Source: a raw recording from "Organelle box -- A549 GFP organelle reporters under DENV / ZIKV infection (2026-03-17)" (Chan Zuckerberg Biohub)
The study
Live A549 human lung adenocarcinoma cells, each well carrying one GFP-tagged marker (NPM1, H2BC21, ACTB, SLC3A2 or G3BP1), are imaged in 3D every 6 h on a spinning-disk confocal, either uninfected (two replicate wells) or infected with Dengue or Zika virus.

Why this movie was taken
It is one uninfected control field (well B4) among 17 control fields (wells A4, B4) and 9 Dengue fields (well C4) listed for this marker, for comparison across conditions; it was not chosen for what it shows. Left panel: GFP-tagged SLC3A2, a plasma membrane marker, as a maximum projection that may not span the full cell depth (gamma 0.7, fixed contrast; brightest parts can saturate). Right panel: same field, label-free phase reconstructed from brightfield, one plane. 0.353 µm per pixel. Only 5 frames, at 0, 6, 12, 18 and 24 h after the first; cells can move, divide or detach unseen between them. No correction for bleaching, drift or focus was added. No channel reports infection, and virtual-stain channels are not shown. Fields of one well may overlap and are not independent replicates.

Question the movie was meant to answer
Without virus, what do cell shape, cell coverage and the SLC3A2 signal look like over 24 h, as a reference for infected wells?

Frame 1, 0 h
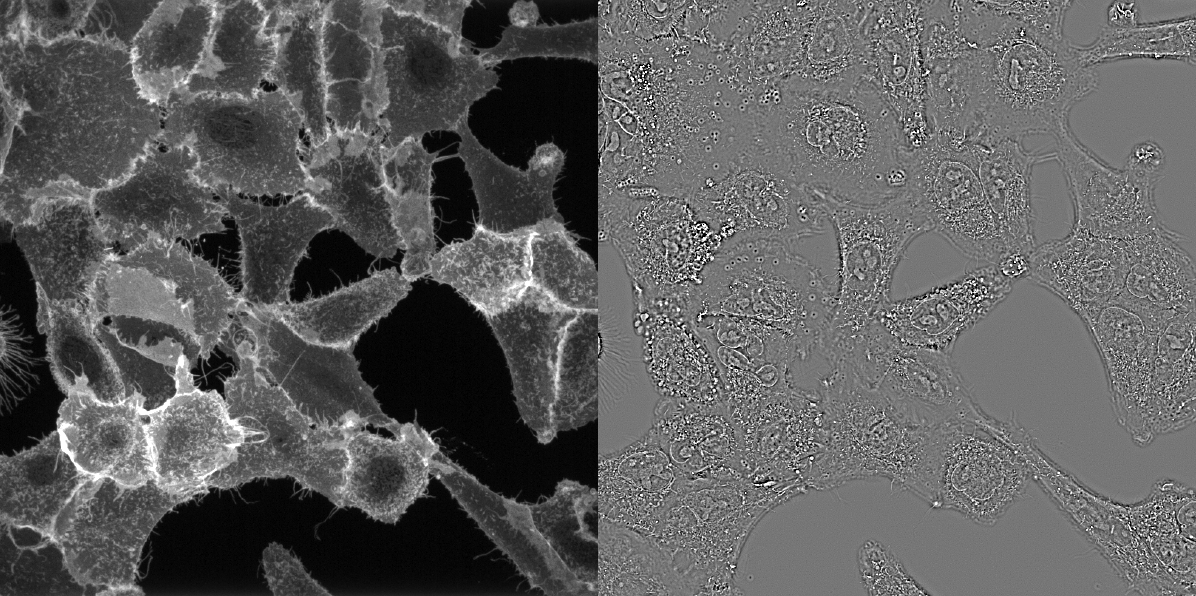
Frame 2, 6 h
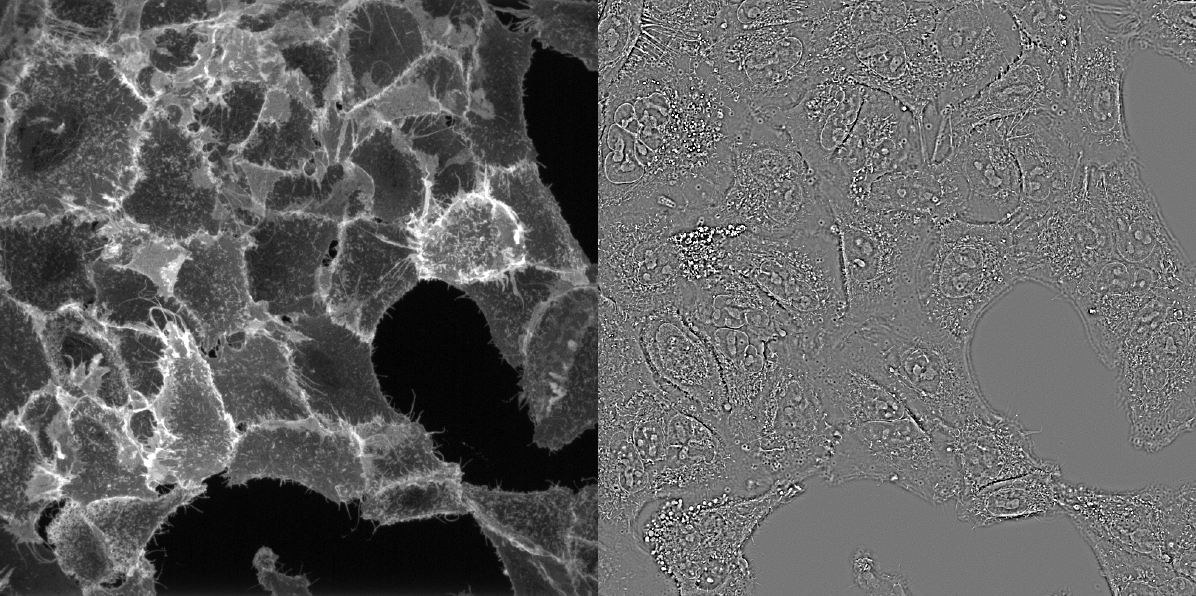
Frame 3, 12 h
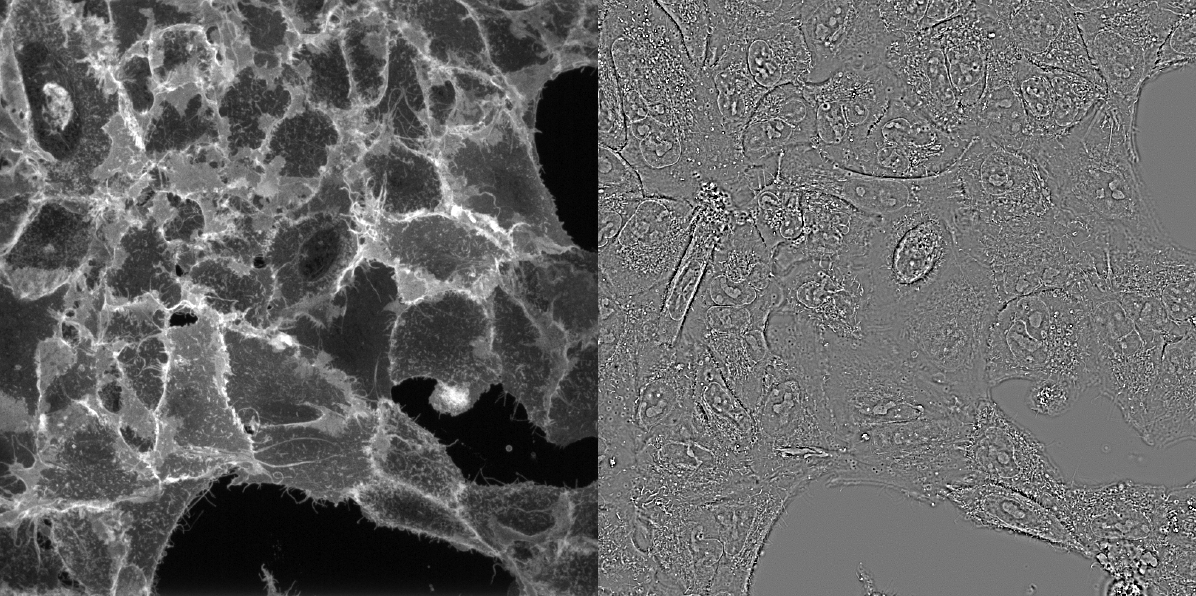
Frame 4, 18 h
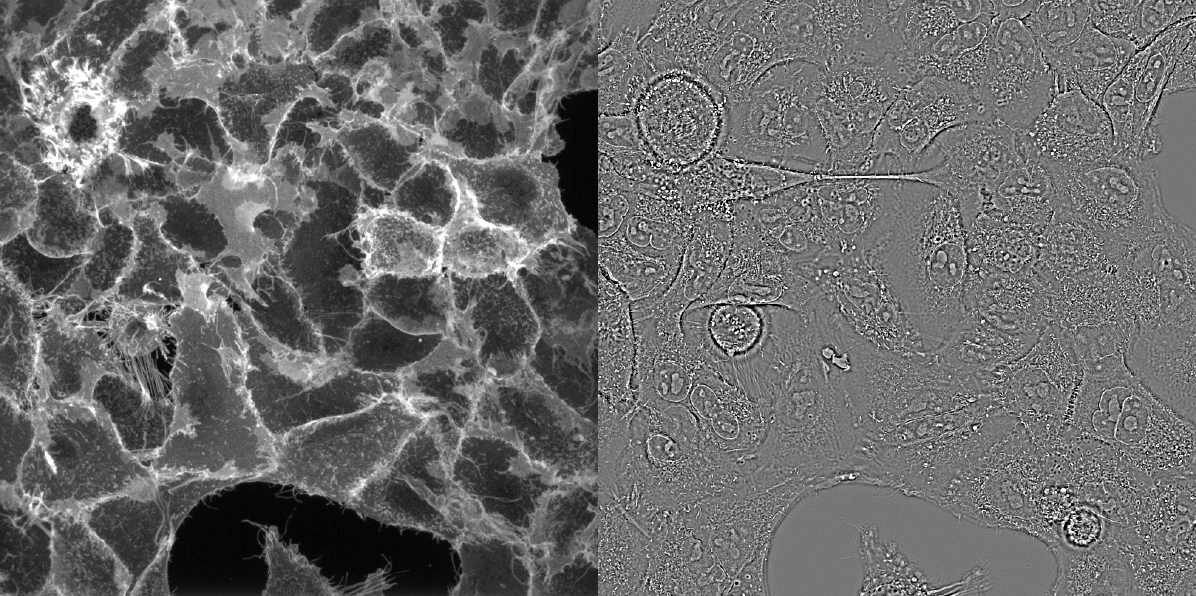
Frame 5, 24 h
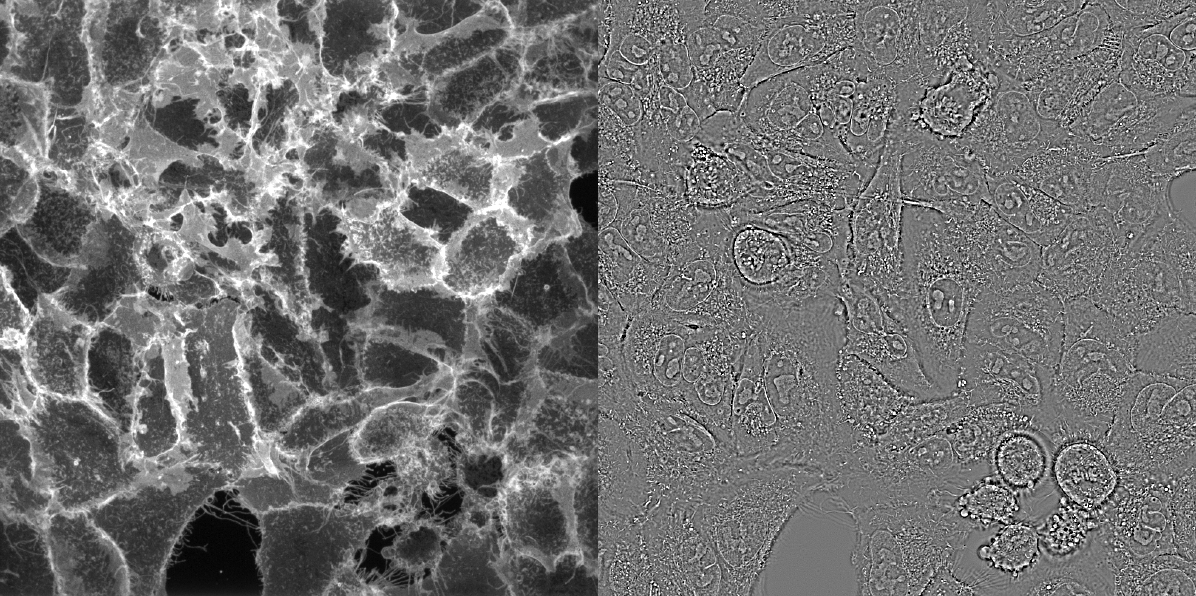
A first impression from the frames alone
A cluster of about five rounded cells forms without virus, two smooth and the others lobed, over ground where the SLC3A2 sheet has opened. Seen: phase shows granular raised bodies at the border at 12 h, one small round body at 18 h, and about five rounded cells touching each other at 24 h. SLC3A2 does not outline these cells clearly at 24 h. Instead it shows new holes crossed by thin strands at that spot. Known: mitotic cells usually round while still tethered by retraction fibres, whereas dying cells bleb and loosen. Inference: the weak outlines and open ground suggest that much of each cell lies above the projected depth and is poorly attached. The clustering suggests a local cause, such as death spreading between neighbours, local crowding or extrusion, possibly with mitosis mixed in. This matters because the same look in a Dengue or Zika well could be read as a viral cytopathic effect.

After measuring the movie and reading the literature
Mixed cluster of rounded cells without virus
In one virus-free field, five rounded cells touch or nearly touch at 24 hours; one looks mid-division, two could be newly divided sisters, one is undecided and one looks degenerate, so the group cannot be read as death spreading, but division was not tested either.

What could not be tested comes first. There is no DNA or death signal, the GFP projection has unknown depth, and the cluster appears in the last frame. Division, death and attachment of these cells are therefore inferences.

Seen: five raised cells gather at the lower right at 24 h, in one of four control fields. A looser group appears in one other control field of the same well, and only at links of 80 px or more. The cells differ. One of five is a smooth sphere with a band resembling a metaphase plate. Two of five are blebbed and fit sisters, though the smooth fifth-size match (A is as large as either) makes the pairing non-unique. One is undecided. One is granular, in a place already occupied at 18 h.

The sheet did not simply open. Bare area in the window fell from 713 to 208 µm², because an existing gap closed. About 133 µm² of new strand-crossed slits did appear, 81% of all newly bared area in the field. Retraction fibres tethering dividing cells are known (PMC7614879). Yet slits are a poor sign of such cells: only 10 of 28 marked bodies had newly opened ground, and none of the other three raised bodies in this frame did.

Blebbing need not mean death: in four of five places that could be followed, flat cells or closed sheet came next; the fifth is ambiguous. Cell identity over 6 h is inferred, and the places were not random.

Chance: all five linked occurs in 0.2-0.8% of random placements; treating the blebbed pair as one event and dropping the old body gives 4-9%. Pooled tests disagree: p<0.001 with most pairs unmerged, p 0.28 with pairs merged. Hand marking and choice of the frame weaken both.

Could the display have made it? Projection of limited depth can hide rims and upper membrane, and may explain why three of five lack an outline; gamma and thresholds alter measured areas. It is unlikely to have made the slits, since phase shows smooth ground at the main ones, nor the round contours, which phase shows independently, though in one plane. Six-hour sampling hides how the group formed.

I favour a few coincident divisions beside one degenerating body (about 50%) over spreading death (about 15%), with about 17% undecided. What is left as new is one grouped example. It shows that rounded, partly blebbed groups can occur without virus; how often is unknown.

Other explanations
1. Death spreading between neighbours or local toxicity (about 15%). For: E and the 12-18 h granular bodies sit there; C and D bleb; granular bodies persist elsewhere too. Against: A and B are smooth; blebbed groups were followed by flat cells. Rising coverage of the whole field is only weak evidence against. Needs a caspase reporter: not possible here.
2. Extrusion or loose cells landed on the sheet (about 8% as main cause). For: A and E overlie sheet signal. Against: B and D have GFP rims; D stands on formerly open ground with fibres round it. Needs z-stacks: not possible here.
3. The dying body induces neighbours to divide, or a synchronised clone divides (about 8%). For: position and timing. Against: no excess of close events in the other frames (2 against 3.06 expected, p 0.82); no lineage data.
4. Imaging artefact (about 2%). Both channels agree; see the report.
CLUSTERING BY CHANCE: eight bodies placed at random gave five linked in 0.16% (75 px) to 0.8% (90 px) of runs; 0 of 20,000 at 60 px. Merging C+D and dropping E gave three linked in 3.7% to 9%. Over 14 frames with sister-like pairs merged: 6 close event pairs against 4.45 expected, p 0.28; 4 of the 6 come from this frame. The frame was picked for its cluster, so its small values overstate the case; the merging also assumes the favoured reading. An earlier pooled test gave p<0.001 with and without this frame, the opposite answer; it left many sister-like pairs unmerged, so whether bodies cluster beyond sister pairs is unsettled.

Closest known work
Nearest opened: PMC7614879 (passages): dividing cells partly de-adhere, stay tethered by thin retraction fibres, and daughters respread over the mother's footprint. Same: round cells with strands over bare ground. Differs: MCF10A and Ras; no clusters in the passages read. Left as new: only one example of such bodies grouped in an uninfected A549 field.
PMC11744050 (opened): rounding in MDCK monolayers can produce leaks between dividing and non-dividing cells. Differs: tracer assay, confluent polarised cells.
PMC6400930 (opened): dying cells make adjacent stem cells divide in zebrafish epidermis; resembles rival 3, other tissue.
PMC7018508 (opened): cycle lengths correlate up to second cousins in neuroblastoma cells, but it found no significant regional difference in cycle length, so it does not show spatial bursts.
PMC8490981 (opened): no match for 'bleb', so no support for the C/D reading. PMC5505699 (opened): mitotic deadhesion and entosis; no A549 passage returned.
Titles/abstracts only: PMC4696517 (mitotic rounding against confinement); PMC6249643 and PMC11180103 (label-free cytopathic-effect imaging; uninfected clusters not checked).

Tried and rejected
Automatic phase-energy detection marked dozens of ordinary cells per frame, so bodies were marked by hand, unblinded; counts are soft. Hole fraction around bodies did not separate them from random places (10 of 28 newly holed), and large open gaps confound it. The pooled nearest-neighbour test (p<0.001) was set aside for unmerged pairs; the pair-merged test (p 0.28) merges up to 90 px and so may erase real clustering. Phase registration was meaningless because texture decorrelates over 6 h. Height and basal contact could not be measured.

